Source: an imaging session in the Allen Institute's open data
# A motor cortex neuron that brightened without learning when to be active

For nearly an hour, one neuron in the motor cortex of a mouse controlled the animal's water. Over the first half hour the time needed to earn a drop fell from 7.2 to 3.7 seconds. That looks like a mouse learning to switch a neuron on when asked. Yet the neuron never became more active during trials than between them, and its signal would have earned water just as quickly with the moments scrambled. What changed was its steady glow, which rose by 10% while that of its neighbours did not.

Those neighbours followed the task closely. They became active together at the start of each trial, answered the movements of the water spout, and quietened while the mouse drank. One of them had controlled the spout earlier that day, under an easier threshold, and its timing had helped. Because the second cell moved the spout almost at random, the session also shows what the spout's movement does to the cortex.

## The circuit and the task

Layer 2/3 of motor cortex lies between sensation and action. In the whisker part of motor cortex, where its inputs have been mapped, its pyramidal cells are excited by touch cortex and by the thalamus, and the same inputs recruit local inhibition (Goz and Hooks, 2023). A brain-computer interface asks whether an animal can bring one such cell under control. In published work with this task, mice did so within tens of trials. The chosen cell came to drive the spout in brief bursts just before reward, and most surrounding cells changed little (Daie and colleagues, 2026, a preprint).

Here a five-month-old female mouse was imaged 125 micrometres deep in primary motor cortex, about 19 times a second. Her cortical neurons carried the red calcium indicator jRGECO1a, the presumed source of the signals, which brightens when a cell fires and is expressed in this line mainly by excitatory cells. She had also received a virus aimed at the locus coeruleus, the source of cortical noradrenaline, but no signal here can be assigned to that system. The experimenter outlined 20 cells. Two outlines evidently overlapped and are counted once, leaving 19. Their signals are noisy and include light from surrounding fibres, so the percentages below are changes in fluorescence and are not firing rates.

Each trial began with the spout withdrawing by about 7 millimetres, followed 0.2 seconds later by a tone. Whenever the target cell's brightness exceeded a threshold, set separately for each target, the spout stepped closer. About eleven steps within ten seconds brought it into position, and a lick then released water. One cell, the first target, held control for 43 trials over seven minutes. After a six-minute break, a second target took over for 305 trials and 56 minutes. How much training the mouse had already had is not recorded. Unless stated otherwise, the numbers come from the long second block.

## The population bursts at the start and quietens during drinking

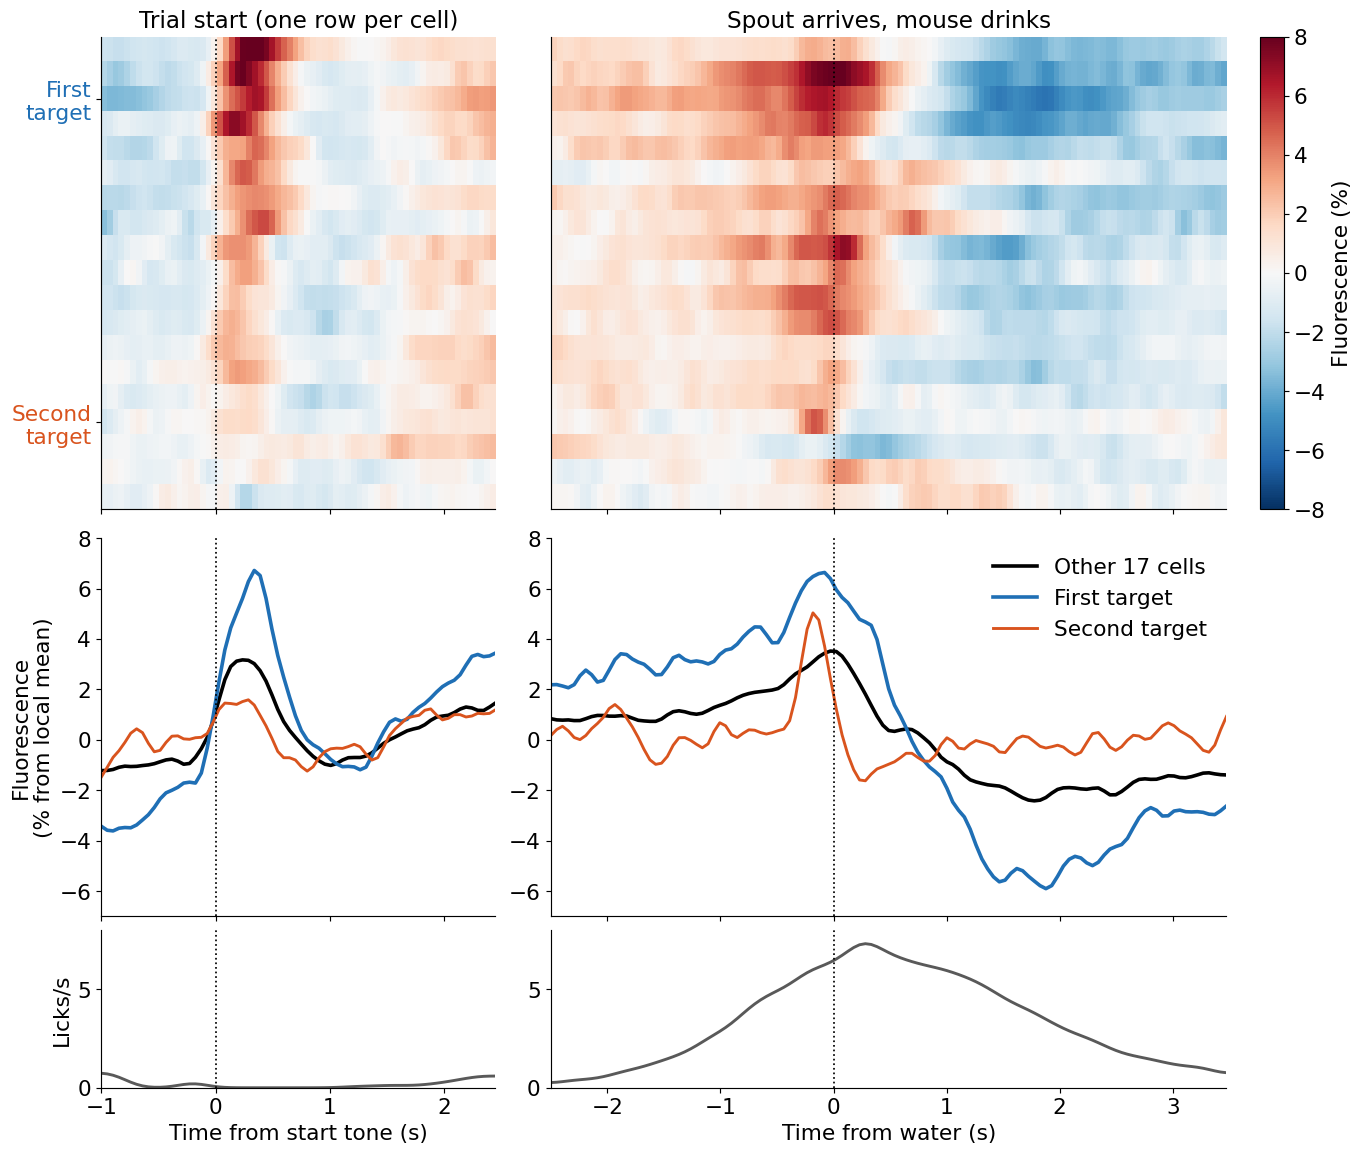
The start of a trial brightened 16 of the 19 cells beyond chance, although the weaker responses may belong to surrounding fibres. The median cell brightened by 3.5% and the strongest by 8.5%. The burst began at about the time of the tone and was over within a second. The withdrawing spout and the tone came too close together to say which caused it. The tongue was not touching the spout at that time, and brain movement predicted only 0.1 of the 3.9% by which the 17 non-target cells rose on average.

The burst had a stable internal order. Its midpoint came 0.17 seconds after the tone in the earliest cell and 0.38 seconds after it in the latest. That order repeated between the first and second halves of the block (correlation 0.81). The order in which cells began to rise was not reliable, so the cells may differ mainly in how long they stay active. A common input, sensory or arousing, that some cells prolong more than others would give this pattern.

Activity climbed again as the spout came near. It stayed low through the first eight steps and rose over the last few, in quick and slow trials alike. The mouse's tongue first touched the spout after eight to ten steps in 92% of rewarded trials, so the climb probably reflects reaching for the spout and touching it.

The climb reversed when the spout stopped and water came, about 0.1 seconds apart. The population peaked at delivery, fell halfway within half a second and was lowest after 1.8 seconds. Between one and three seconds after water, 14 of the 19 cells were dimmer than they had been while waiting for the spout, and none was reliably brighter. Five fell below even their level just before a trial.

The amount of licking does not explain this fall. When the mouse licked 5.8 times a second before water, the non-target cells were 2.3% above their average. When she licked 5.6 times a second after water, they were 2.0% below it. About half of that gap, however, opens without any water. In 57 trials the spout stalled for over a second while she was licking about as fast, and the cells sank to their average level. Much of the fall is therefore probably the fading of their response to the spout's steps, described below.

At the same delay after a step, the cells were still 1.2% dimmer during drinking than during a stall. The brain shifted by about 1.5 micrometres around reward, but that predicts a fall of only 0.3%. The cells may lose the drive that accompanies effortful reaching, or they may be actively inhibited. Other work found that pyramidal cells in motor cortex respond to a new reward and stop responding once it is familiar (Lee and colleagues, 2022), which would fit a practised animal.

A few cells departed from the pattern, none beyond doubt. One dipped briefly by about 2% at trial start, which could be chance, and rose during early drinking. Two others also stayed raised for a second or so after water. Another dimmed as the spout arrived, but it was unusually sensitive to brain movement, which explains about half of its dip.

## Timing helped one target and not the other

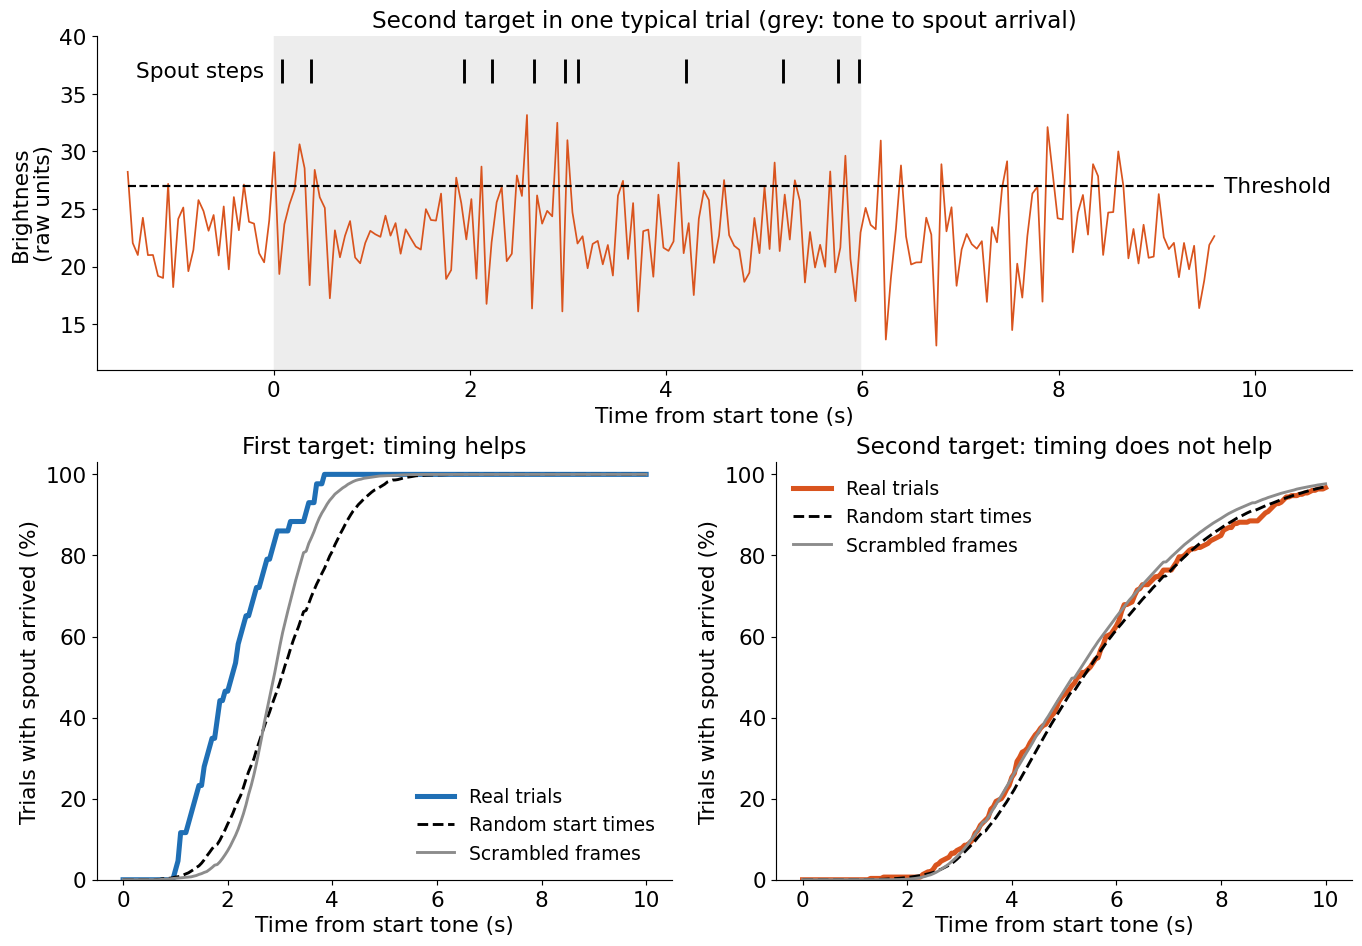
The first target was among the most strongly task-driven cells in the field. While in control it rose by 11% at trial start and stayed high until the spout arrived. It was above threshold for 52% of the time during trials and 35% of the time between them. All 43 trials succeeded, in a median of 2.1 seconds, with no improvement across the block.

The worth of that timing can be measured by replaying a cell's recorded signal through the rule that moved the spout. Such replays reproduced the real trial durations well (correlations of 0.85 and 0.91 for the two targets). Started at random moments instead of at the tone, the first target's signal needed 3.0 seconds. Its timing thus saved almost a second per trial, although the threshold was so lenient that the random starts all succeeded too.

The second target barely followed the task. Its response at trial start was only 1.6%. Its brightness during trials and during drinking differed by less than 0.5%, against 6.3% for the first target. About 95% of its rapid variation did not carry over from one image frame to the next, which is the mark of measurement noise; the figure was 92% for the median cell and about 80% for the first target. Of its threshold crossings, 79% lasted a single frame.

It nevertheless earned water on 295 of 305 trials, in a median of 5.3 seconds. Random start times also gave 5.3 seconds and 97% success. Scrambling the order of frames within 20-second stretches, which destroys every calcium transient, gave 5.2 seconds. Even the cell's narrow peak just before water, visible in the first figure, is largely reproduced by scrambled data, because a trial can only end just after an upward flicker. The spout was being moved mostly by noise riding on the cell's baseline.

The first target's greater speed came mainly from its easier threshold, which sat 0.2 standard deviations above its mean, against 1.1 initially for the second. With these margins exchanged in a replay, the first target needed 7.4 seconds and the second, in its early trials, only 2.6.

## The second target grew steadily brighter

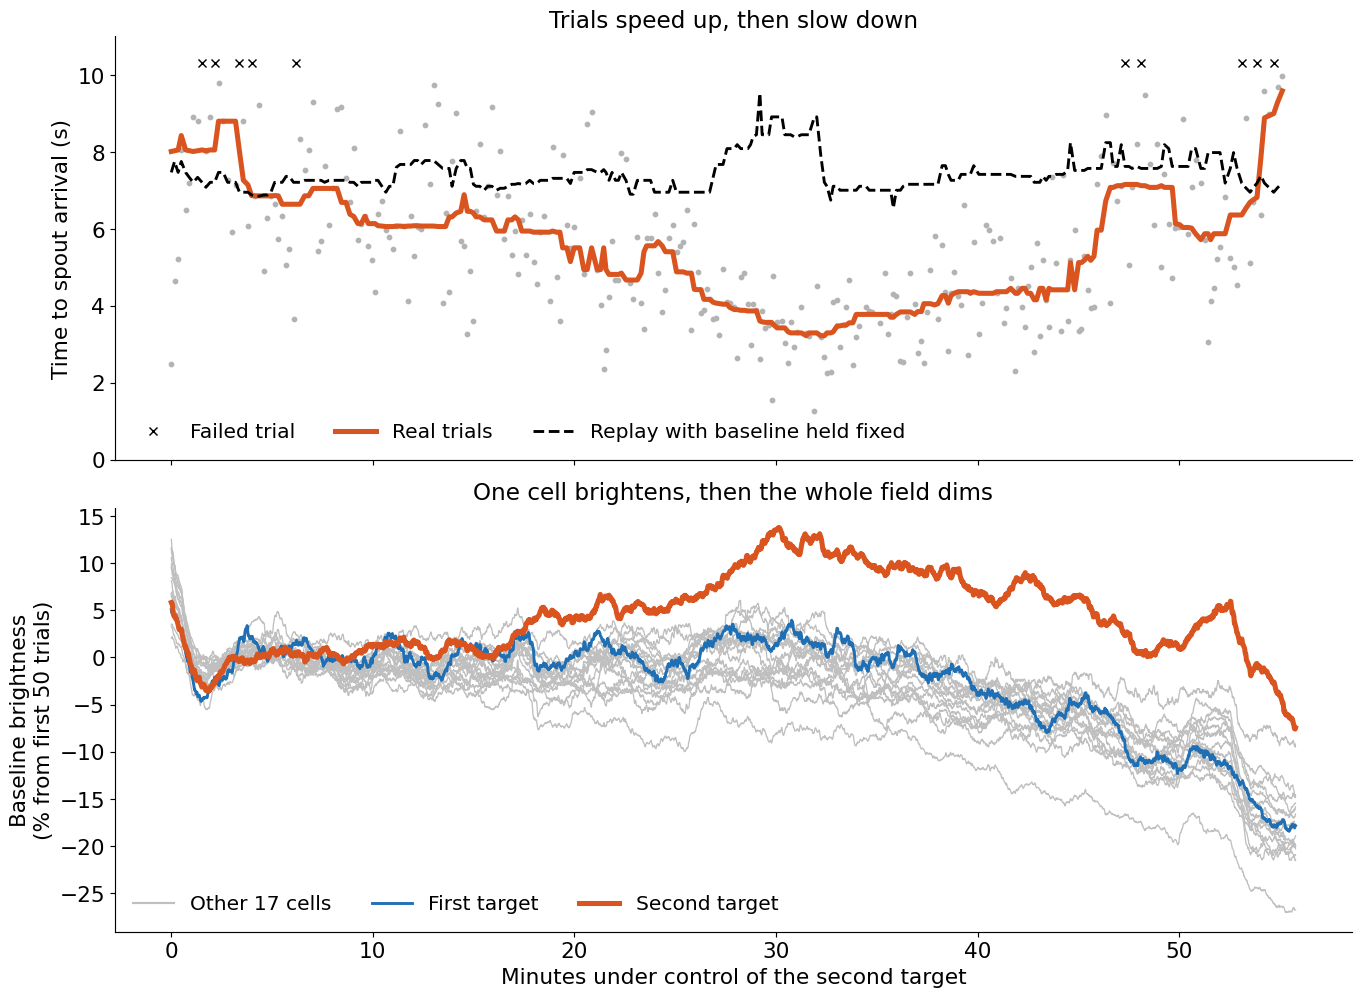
With noise doing the pushing, a small change in baseline has a large effect. The second target's baseline changed little for the first 17 minutes of its control, then climbed in two stages. In trials 171 to 220, between 31 and 40 minutes, it was 10% brighter than in the first 50 trials. Over the same interval the other 18 cells changed by between minus 9% and plus 1%, with a median of minus 1%. The share of time the target spent above threshold rose from 14% to 31%, and the median trial shortened from 7.2 to 3.7 seconds.

The baseline accounts for essentially all of the gain. In a replay with the baseline held at its early level, those later trials still took 7.1 seconds. The rise also ignored the structure of the task: it was 10% during trials and 11% between them, and it lifted the cell's dimmest seconds as much as its brightest. This had a cost, since a new trial waited for the cell to stay below threshold. Rewards rose only from 4.6 to 5.7 a minute.

Is the brightening biological? Several things suggest it could be. It singled out the one rewarded cell. That cell's brightness relative to its neighbours was unchanged from the first block to the start of the second, so the rise was not already under way. The measured drift in focus predicts a change of under 1%, in the opposite direction. And the cell's slower, calcium-like fluctuations doubled in variance between the first 106 trials and the last 135, although a few other cells gained 1.5- to 2-fold, depending on the timescale.

Other things argue for caution. One cell in 19 could be the greatest riser by chance, and another cell drifted downward by nearly as much with no reward attached to it. A rise in resting calcium from stress, or a local optical change in the slowly shifting tissue, would look much the same. The change also came later than the published learning, which appeared within tens of trials, and it took a different form.

One guess is that the cell became tonically more excitable. When rewards follow a cell's fluctuations only weakly, there is little information about when it should fire, but any lasting increase in its activity still pays. The session establishes the brightening and its effect on the spout. It does not establish that reward caused it.

## The late failures came from a fading image

Performance then unravelled. The last 15 trials took a median of 8.9 seconds, and three of them failed. Over this period every cell dimmed, by 7 to 18% relative to the best stretch. About half of the loss was gradual and of unknown cause. The rest came as a sudden 7% drop across the whole field at 53 minutes. So abrupt and widespread a change is most likely optical, for example a loss of water under the microscope lens.

Relative to its neighbours the second target was now at its brightest, 17% above where it began, but the threshold did not follow the fading image. With the shared dimming removed, the replayed final trials took 2.5 seconds. The mouse still collected every reward that arrived, typically within 0.15 seconds. There were signs of waning interest: she licked about 10 times in the three seconds after water, down from 16, and the population's start burst was halved in the last 85 trials. The dimming alone, however, is enough to explain the slowing.

## The spout's movements drive the cortex

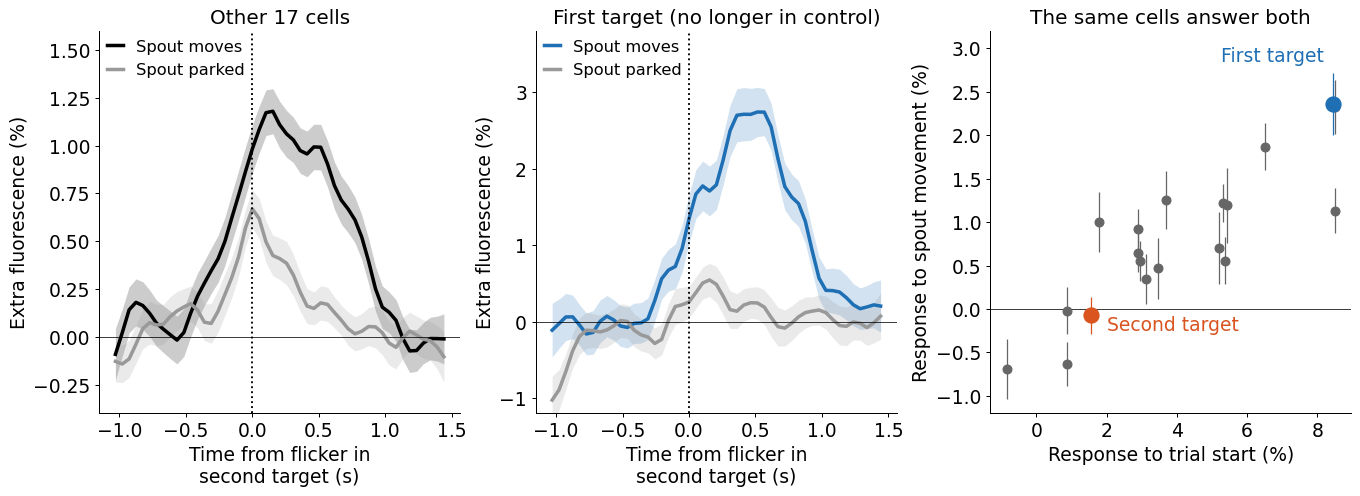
In an interface that works well, cause and effect are tangled, because neurons move the spout and the moving spout stimulates the animal. Here the second target's flickers supplied nearly random nudges. During trials, a large flicker produced on average 0.6 extra steps. Between trials the same flickers occurred with the spout parked.

Flickers in both conditions coincided with a small, roughly symmetrical rise in the other cells, as expected from shared activity and shared light. Only when the spout moved did a lasting response follow. Across about 1,300 such flickers, the non-target cells were 0.76% brighter 0.2 to 0.7 seconds afterwards than in the matching period before (standard error 0.13). With the spout parked the difference was 0.10%, and after mid-trial flickers in cells that controlled nothing it averaged 0.04%. At least seven of the 19 cells showed the response individually, and it faded in about a second.

The response was nearly as large, 0.68%, when the spout had taken at most four steps and was beyond the tongue's reach. Measured brain movement did not account for it. Cells with large start bursts had large responses to the spout (correlation 0.86), although differences in signal quality between cells could inflate that figure.

In the published version of the task a pole on the spout brushes the whiskers, so touch input to layer 2/3 is a plausible route. The sound of the motor is another. The cells could also be reporting a small movement that the mouse makes in reply to each step. In every case, part of the activity in this patch of motor cortex is a consequence of the spout's motion.

## The first target may have been exciting itself

The first target had one of the two largest responses to spout movement, 2.4% (standard error 0.4), measured when it no longer controlled anything. The second target had none that could be detected, at minus 0.1%. This may be part of why timing helped only the first. While it was in control, its start burst would move the spout, the moving spout would excite it again, and that would move the spout further.

The handover fits this idea. Under the first target's control the spout took 5.7 steps in the first second, and about one second after the tone the cell was still 10% above its pre-trial level. In the trials just after the handover the spout took 1.5 steps in that second, and the cell's plateau shrank to 1%. The plateau in the non-target cells shrank too, from 4.2% to 0.6%. The first target's plateau partly returned when the second target happened to move the spout early: it was about 4.5% after three or more quick steps and about 1% after one or none.

The start burst, by contrast, survived the loss of control, though its size varied. In the first target it dipped from 11% to 7% after the handover, was back at 11% half an hour later and ended at 7%. In the non-target cells it fell from 6.6% to 4.8% at the handover. What stayed stable was the pattern of strong and weak responders, nearly the same in both blocks (correlation 0.91). The self-exciting loop remains an inference, since faster trials also brought earlier licking, and the mouse may have changed her effort when the task changed.

## What this session adds

These are 19 hand-picked cells in one mouse on one day. Within that limit, they show a superficial motor population that is engaged by the start of a trial, driven by the steps of the spout and quiet once the spout stops and the mouse drinks. A cell that belongs to this pattern gained about a second per trial from it, but speed depended far more on where the threshold sat. A cell largely outside the pattern did not join it in 305 trials, perhaps because a rule that paid out 97% of the time on noise gave it little reason to. Its steady brightening, the one change specific to it, is either an unusual, untimed form of conditioning or a coincidence. Recording its spikes, or following equally quiet cells that were never rewarded, would help tell the two apart.

